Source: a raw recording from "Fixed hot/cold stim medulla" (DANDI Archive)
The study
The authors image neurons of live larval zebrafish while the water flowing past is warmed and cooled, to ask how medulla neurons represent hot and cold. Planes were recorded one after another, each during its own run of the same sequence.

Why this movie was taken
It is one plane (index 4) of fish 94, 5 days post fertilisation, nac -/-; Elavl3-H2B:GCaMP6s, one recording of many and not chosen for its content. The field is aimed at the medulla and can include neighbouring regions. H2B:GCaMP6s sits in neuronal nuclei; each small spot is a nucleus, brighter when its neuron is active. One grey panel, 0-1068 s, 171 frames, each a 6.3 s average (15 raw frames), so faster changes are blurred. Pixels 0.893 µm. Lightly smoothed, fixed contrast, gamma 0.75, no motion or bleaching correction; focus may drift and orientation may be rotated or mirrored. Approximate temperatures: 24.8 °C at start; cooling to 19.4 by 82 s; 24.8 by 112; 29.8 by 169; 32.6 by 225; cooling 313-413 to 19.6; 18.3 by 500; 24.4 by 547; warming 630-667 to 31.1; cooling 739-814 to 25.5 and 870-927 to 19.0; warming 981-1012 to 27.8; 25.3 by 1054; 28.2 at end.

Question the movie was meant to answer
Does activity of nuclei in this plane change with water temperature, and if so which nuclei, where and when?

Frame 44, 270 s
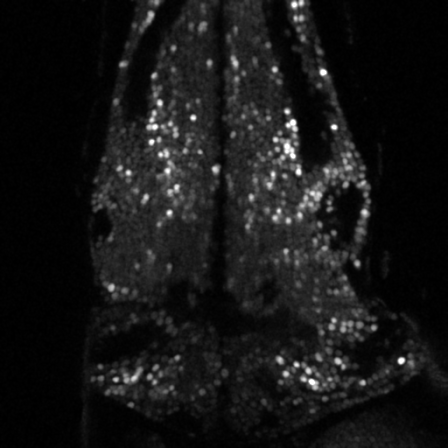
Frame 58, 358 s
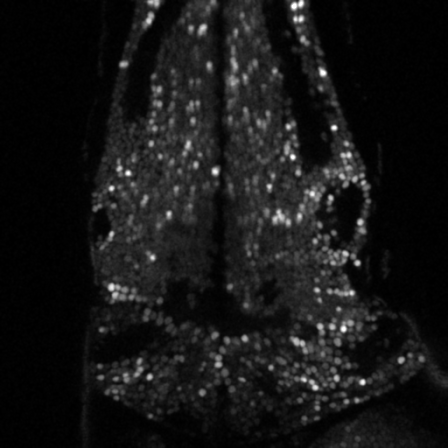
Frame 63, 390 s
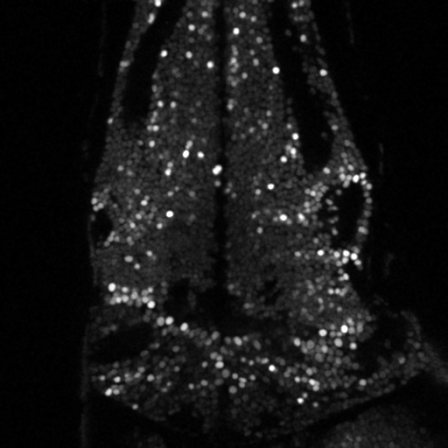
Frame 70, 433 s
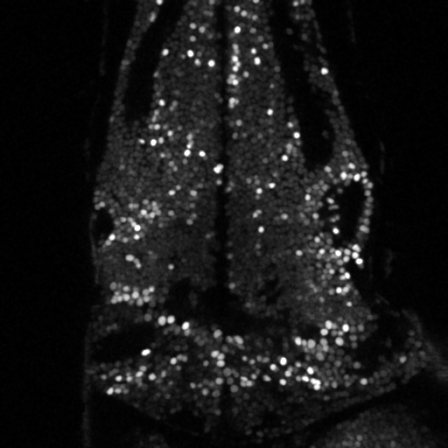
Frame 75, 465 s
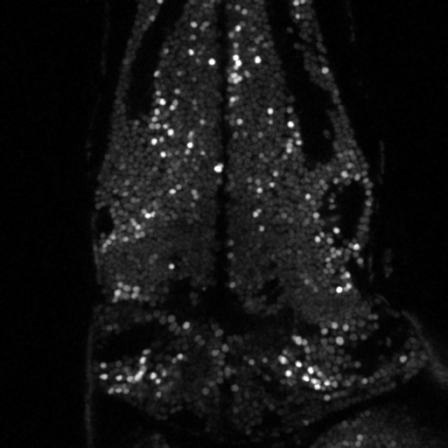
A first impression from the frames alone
Lateral row responds to cooling mainly when the water starts hot, as if it remembers heat. The row brightens strongly while the water falls from about 32 °C, much of it before the water drops below baseline. It rises modestly in the slower fall from 31 °C (frames 117-130) and barely in the third cooling to similar cold from about 25 °C (frames 140-151). Neither absolute cold nor falling rate alone explains this. Release from heat, size of the drop or heat-dependent sensitisation could. Its rise began during the hot hold, so slow heat drive may contribute. The main rival is a sampled layer that differs between the coolings, although the notes report the same order of sizes in neighbouring planes.

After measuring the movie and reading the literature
Some brain cells respond when heat ends
In one larval zebrafish, a group of nerve cells at the front edge of the hindbrain lit up when hot water cooled, and in the clearest plane 21 of 23 of them gave less than half that response to an equally large cooling that started from mild water.

What cannot be tested comes first: this is one fish, with one fixed order of stimuli, and the two other fish were imaged elsewhere. One neighbouring plane speaks against a strict need for heat.

The observation itself is real. In the main plane the row's ten nuclei had median dF/F0 of 10.2, 2.2 and 0.45 for coolings from 32, 31 and 24.5 °C. The last was smaller than the second in 9/10. The first cooling, with no heat before it, gave 0.7. Loss of focus is unlikely: structure around the row matches in the later coolings, and medulla cells in the same frames respond to the last cooling. Averaging 6.3 s blurs onset times but cannot remove a response lasting a minute. Fixed contrast and slight saturation would shrink the largest peaks, not create the difference. One plane is not a projection. No excerpting is involved, as the whole run is shown.

The main plane alone does not settle the cause. Only 4/10 nuclei are individually heat-gated, and drop size alone fits the whole trace as well as heat-gated drop (R2 0.91 and 0.92). Predicting the coolings left out of the fit favours the heat-gated form (error 0.74 against 2.74).

Plane 1 is the strong case. A bilateral group there responds to a 6.0 °C fall from 31.6 °C with 8-9, to a faster 5.7 °C fall from 24.6 °C with 0.5-0.7, and to the first cooling with about 0.2; 21/23 nuclei are heat-gated. Absolute cold, rate and drop size fail there, and habituation is not needed. The response starts near 28 °C, while the water is still above baseline. Without choosing boxes, 42 of 200 responsive nuclei in that plane follow the rule, and they cluster.

Over four planes 31/45 row nuclei are heat-gated. Plane 3 has 4/7. Plane 5 has 2/5, and its row responded to the first cooling before any heat. In planes 4 and 5 heat-gated nuclei do not cluster field-wide. So the row is mixed, and its identity with the plane 1 group is inferred.

'Memory' is wider than the data. Rebound from inhibition, sensitisation and a post-heat behavioural state would look alike, and the best model still over-predicts the last cooling. The rise in the first hot hold did not recur in the second (1.17 against 0.11).

The record has no results. The nearest opened paper, PMC10310322, reports slow-cooling cells in larval zebrafish; mouse cortical cooling cells signal change from any start (PMC9946826). What is left as new is the start dependence in a local group. Shuffled equal ramps in more fish would decide.

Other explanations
1. Size of drop against an adapting level (20% as main account): fits the whole main-plane trace (R2 0.91) and many medial row cells that fire in cooling 2 only. Against: predicts cooling 4 at 13.0 in plane 1 (1.0 seen) and 7.6 in the main plane (1.1 seen) when held out.
2. Habituation, since cooling 4 starts about 55 s after 3 (10%): possible in plane 5, where cooling 1 exceeds 4 in 3/5. In plane 1 cooling 1, with nothing before it, is also near silent, so it is not needed there.
3. Focal plane differing between coolings (under 5% as main cause): structure matches, dim nuclei visible, other cold cells respond, order kept in four planes. Early frames match less well, so cooling 1 is the least secure comparison.
4. Absolute cold or rate alone (under 3%): R2 0.08-0.16 and 0.53-0.66.
5. A fixed temperature window crossed by cooling (about 5%): cooling 5 evokes nothing, but it lasts only about 26 s and never exceeds about 28 °C, so a window above 28 °C remains open.
6. Behaviour or state after heat: no swimming record. Blur does not track the row (r 0.12-0.22); fictive swimming not excluded.

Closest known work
Nearest opened: PMC10310322 (MINE, larval zebrafish heat imaging; passages read). Same: H2B:GCaMP6s larvae; a temperature-driven class (cluster 4) tuned to slow cooling, enriched in the forebrain. Differs: random laser heating only; in the passages read no equal coolings from hot and neutral starts and no such row.
PMC9946826 (mouse cortex; passages read). Same: cooling tested from several adapted temperatures. Differs: cooling responses there follow the size of change at every start temperature, the opposite of the plane 1 group.
PMC5142811 (C. elegans; passages read). Same: thermal history and adaptation to noxious heat. Differs: animal, cells, direction of response.
PMC10624821 (Drosophila; abstract only): ON responses independent of absolute temperature.
PMC5985529, recalled as the 2018 zebrafish heat paper, could not be opened; a lead for heat-OFF cells, untested.
Left as new: near silence to a matched cooling from neutral water, in a localised group.

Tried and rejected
- Registration failed on a library argument; rerun.
- A first contrast subtracted a pre-cooling window with decaying signal, giving negative cooling 4 values in plane 1. Replaced by absolute dF/F0.
- Selection: the boxes were drawn after a map that coloured cooling 2 against 4, and nuclei were required to respond to cooling 2, so part of the 2-4 contrast is selected. Unselected check of every nucleus with cooling 2 >2: heat-gated 42/200, 15/209, 19/162 and 25/245 in planes 1, 3, 4, 5. They cluster in plane 1 (neighbour distance 10.2 px, random 19.2, none of 1000 shuffles as tight), borderline in plane 3 (p=0.051), not in planes 4 (p=0.92) or 5 (p=0.12). Field-wide, cooling 3>4 is the minority: 73/200 and 70/162 in planes 1 and 4.
- A stricter rule that also needs silence in heat: 27, 4, 4, 2 in planes 1, 3, 4, 5; 0 in fish 72 and 71.
- Motion blur as driver: rejected.
- The 163 'cold' nuclei of a check were chosen by their cooling 4 response, so they only show that other cells were in focus and active.

